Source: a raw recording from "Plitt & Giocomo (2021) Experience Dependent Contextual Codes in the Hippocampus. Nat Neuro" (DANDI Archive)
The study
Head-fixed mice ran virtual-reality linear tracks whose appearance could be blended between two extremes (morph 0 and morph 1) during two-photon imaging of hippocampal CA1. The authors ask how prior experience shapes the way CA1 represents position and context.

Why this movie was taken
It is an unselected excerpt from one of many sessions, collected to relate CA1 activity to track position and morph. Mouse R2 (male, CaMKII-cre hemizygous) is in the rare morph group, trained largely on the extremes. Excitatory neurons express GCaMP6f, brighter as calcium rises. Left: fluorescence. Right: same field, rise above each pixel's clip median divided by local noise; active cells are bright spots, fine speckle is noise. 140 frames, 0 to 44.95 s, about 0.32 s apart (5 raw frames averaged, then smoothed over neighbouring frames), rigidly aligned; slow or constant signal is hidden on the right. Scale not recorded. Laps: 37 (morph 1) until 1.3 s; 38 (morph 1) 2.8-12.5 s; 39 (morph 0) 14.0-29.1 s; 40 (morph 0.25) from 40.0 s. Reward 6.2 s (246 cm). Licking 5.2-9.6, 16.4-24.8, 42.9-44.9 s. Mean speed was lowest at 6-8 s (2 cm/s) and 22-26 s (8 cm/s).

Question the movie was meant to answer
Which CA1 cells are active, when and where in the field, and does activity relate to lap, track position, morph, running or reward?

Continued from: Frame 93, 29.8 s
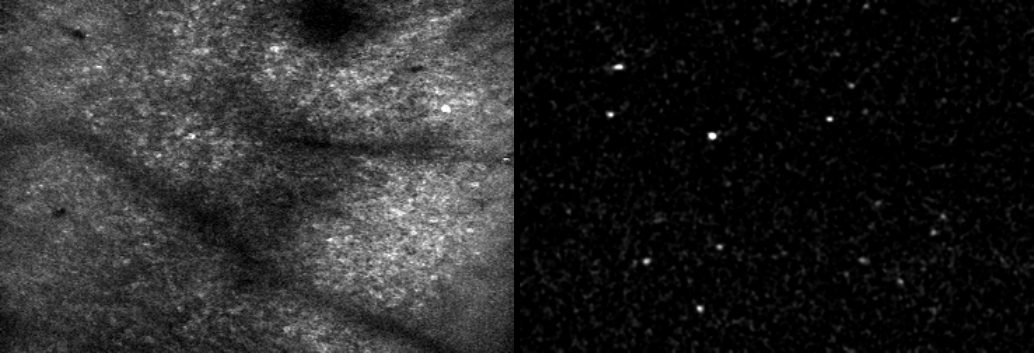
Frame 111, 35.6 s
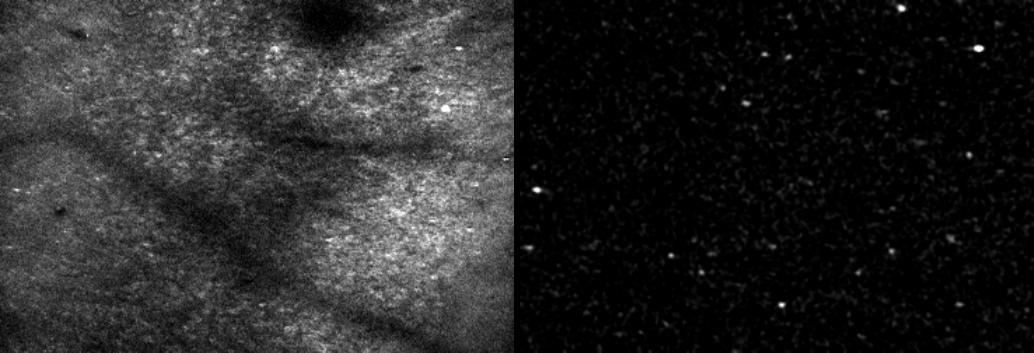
CA1 keeps cycling through small sets of active cells deep in the gap between laps, so turnover does not need a lap in progress. The set present just after lap 39 is mostly faint or gone by 30.7 s, fitting a brief transition response, and within the field only one cell, at the upper margin of the dense lower region, is strong at 31.7 s.

A different cell near it, which also fired late in lap 39, fires hard enough at 32.7 s to show in raw fluorescence, then is near baseline by 33.6 s. Two cells near the lower edge are strong by then. One fades, while the other is still active at 35.6 s, though weaker, suggesting continued spiking. A dense-region cell peaks at 34.6 s, then new ones appear above the steadily bright cell and at the far side.

Licking, reward and track position offer no ready explanation. The mouse keeps running at about 50-70 cm/s, so self-motion or distance run could pace these cells, as could elapsed time: in other work CA1 cells fire in sequence across delays [PMC12588557]. This weakens a position-only reading of turnover on laps.

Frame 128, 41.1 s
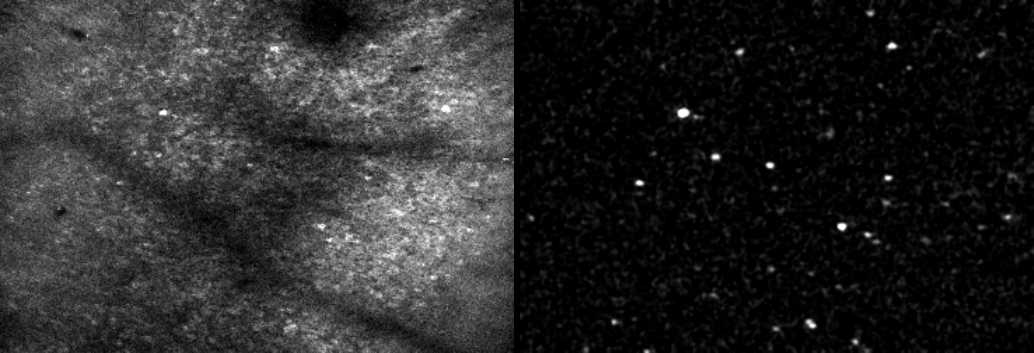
CA1 runs down to sparse activity late in the gap, then reactivates before lap 40 and recruits a broad set about a second into that lap. An upper mid-field cell peaks at 35.9-36.2 s and fades, and by 37.2-37.5 s one mid-field cell is the strongest of very few. By 39.1 s, six or so cells are strong, two of them beside the large dark patch and bright enough to see in raw fluorescence. The track starts at 40.0 s, so it cannot have triggered this group. The mouse runs steadily at about 63-64 cm/s throughout, so neither the lull nor the recovery follows slowing; distance, time or internal activity are likelier.

Most of that group is dim by 40.1 s. The lower-edge cell, weakly active at 36.5 s and then silent, returns and peaks at 39.5-40.1 s, so a cell can fire in separate bouts.

By 41.1 s about ten others are active, including one firing strongly in the upper left, two mid-field and one at the dense region's margin. None matches the cells that opened lap 39 (morph 0), but the upper-left cell sits at the site that fired at 3.2-4.2 s in lap 38 (morph 1), near the same early-track position. Shared position coding with morph 1 is therefore the better candidate.

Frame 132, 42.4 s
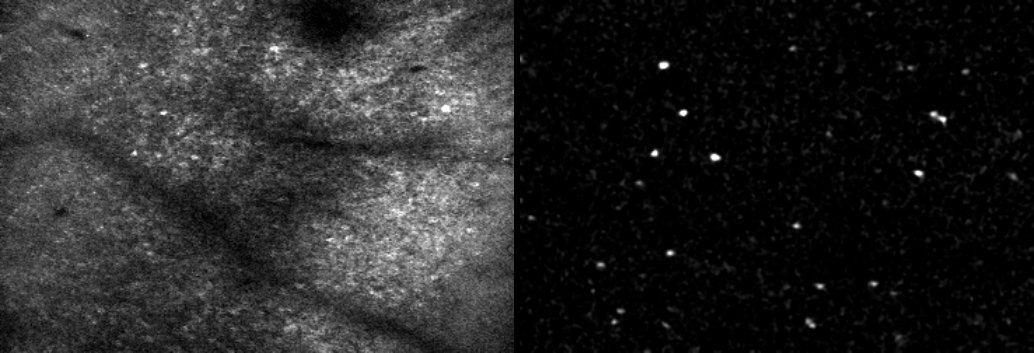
CA1 replaces much of its early-lap set within about 1.3 s of lap 40 (morph 0.25), through staggered handovers around a few cells that keep firing. One mid-field cell weakens sharply by 41.4 s, while the dense region's margin cell holds until then and falls by 41.7 s. In the upper field, one cell stays strong through 41.7 s as its neighbour turns on at 41.4 s, and both then decay.

Next, a touching pair near the steadily bright cell and another cell below it are faint at 41.7 s and strong by 42.0 s. A new upper-left cell then rises abruptly by 42.4 s, visible in raw fluorescence, while the strong one below it weakens. A mid-field cell stays on throughout, perhaps with a wider place field. Farther left, one cell fades as another builds; the second occupies the site that followed the upper-left cell at 4.5-5.2 s in lap 38, so two cells repeat in the same order and at similar positions across morphs 1 and 0.25.

Advancing position is the likeliest driver. Licking starts only at 42.9 s, but in all three laps it begins near 190-200 cm, so anticipation at a learned place could contribute to the latest recruits.

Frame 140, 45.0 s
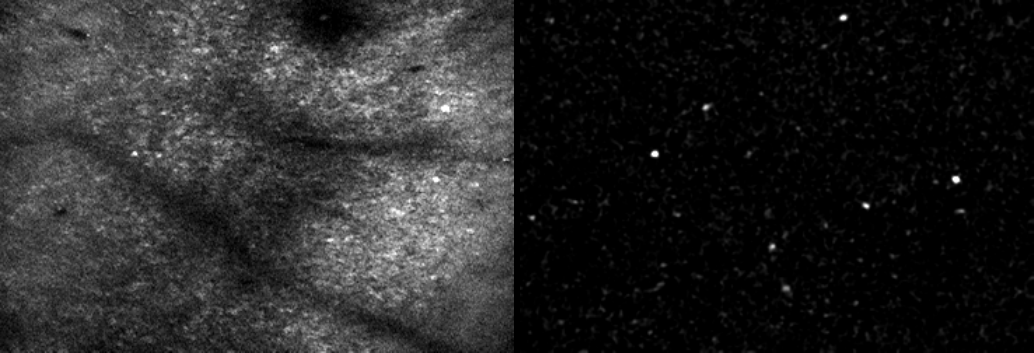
CA1 thins as licking begins in lap 40 (morph 0.25), but its active cells keep handing over, so licking again fails to hold one ensemble on. The pair near the steadily bright cell and the cell below it dim by 42.7 s and are near baseline by 43.0 s. Along the lower dense region, three cells peak in turn from 42.4 to 43.0 s. This sequence starts before licking (42.9 s), which makes advancing position a better explanation.

The mid-left cell strengthens to a plateau from 43.0 s and is still bright at the end, so it is probably still bursting rather than just decaying, and it outlasts the upper-left cell. New dense-region cells rise from 43.7 s, and by 44.6 s a far-side cell fires strongly as one below it dims. A cell also lights up inside the large dark patch, so that patch probably shadows living neurons.

Two dense-region sites fired at matching places in lap 38: one before reward (near 190-220 cm) and one during the reward pause (near 245 cm). The second fires here, more weakly, with no reward recorded, which favours position over reward consumption. Mean speed has fallen to 39 cm/s, so slowing remains a candidate for the thinning.

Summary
CA1 represents experience with a sparse, constantly changing set of excitatory neurons. Each spiking bout admits calcium and brightens GCaMP6f, so most of the sheet stays near baseline while roughly ten to twenty cells stand out during running. Most cells fire for about a second or less before others take over. Turnover ran through lap 38 (2.8-12.5 s), lap 39 (14.0-29.1 s) and early lap 40 (from 40.0 s), and was slower when the mouse slowed, most clearly at 21-28 s.

Activity thinned when the mouse slowed, around reward (6-8 s) and from about 16.5 to 27 s, then returned broadly by 9.7 and 27.8 s. Licking accompanied both thinnings but held no fixed ensemble on.

The same cells returned on the second morph 1 lap. About nine of sixteen that ended lap 37 (0.6-1.6 s) fired again at the end of lap 38 (11-12.6 s), and part of the group in the following gap (2.3-3.2 s) returned at 13.3-14.2 s. These groups were absent at the end of lap 39 (morph 0) and in the gap after it. That gap had its own turnover (30.7-39.5 s) while the mouse ran.

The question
Largely answered for position, suggestively for morph. Cells are scattered across the field. Recurrence at matched late-track positions on two morph 1 laps, far above shifted-map chance, supports position tuning. An earlier set shared by 0-0.3 and 9.7-10.3 s fired about 100 cm apart on the track, so position is not the only organiser.

Lap 39 (morph 0) shared essentially no position-matched set with laps 37, 38 or 40. Lap 40 (morph 0.25) shared four sites with lap 38 (morph 1), at similar positions and in the same order. This fits context remapping, but one lap per morph cannot prove it: in another mouse of the rare group, two morph 0 laps also shared almost nothing, while a third mouse's morph 0 laps repeated clearly. Speed also differed between laps.

Slowing fits the sparse periods. The pre-reward collapse by 6.1 s cannot be caused by reward. One cell active in the reward pause fired weakly near the same place in lap 40 without a recorded reward. Gap turnover shows that track position is not the only driver.

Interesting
1. Two short gaps after morph 1 laps recruited overlapping cells (2.3-3.2 and 13.3-14.2 s), yet the long gap after morph 0 did not. The recurrence is clear; whether it marks the previous context, or distance or time since lap end, is a guess. Aligning many gaps to lap end and next lap start, split by morph and speed, would test it.

2. The morph 0.25 lap resembled morph 1 more than morph 0. Only four sites carry this, so chance cell choice or an unstable morph 0 map could explain it. More laps at 0, 0.25 and 1 with segmented cells would decide.

3. One cell stayed bright in raw fluorescence without a clear transient in the activity map. High indicator expression, poor health or steadily raised calcium could explain it. Its raw signal sits at the display ceiling, so its steadiness cannot be judged there. Unclipped data, calcium-insensitive excitation and histology for indicator-filled nuclei would help separate these.

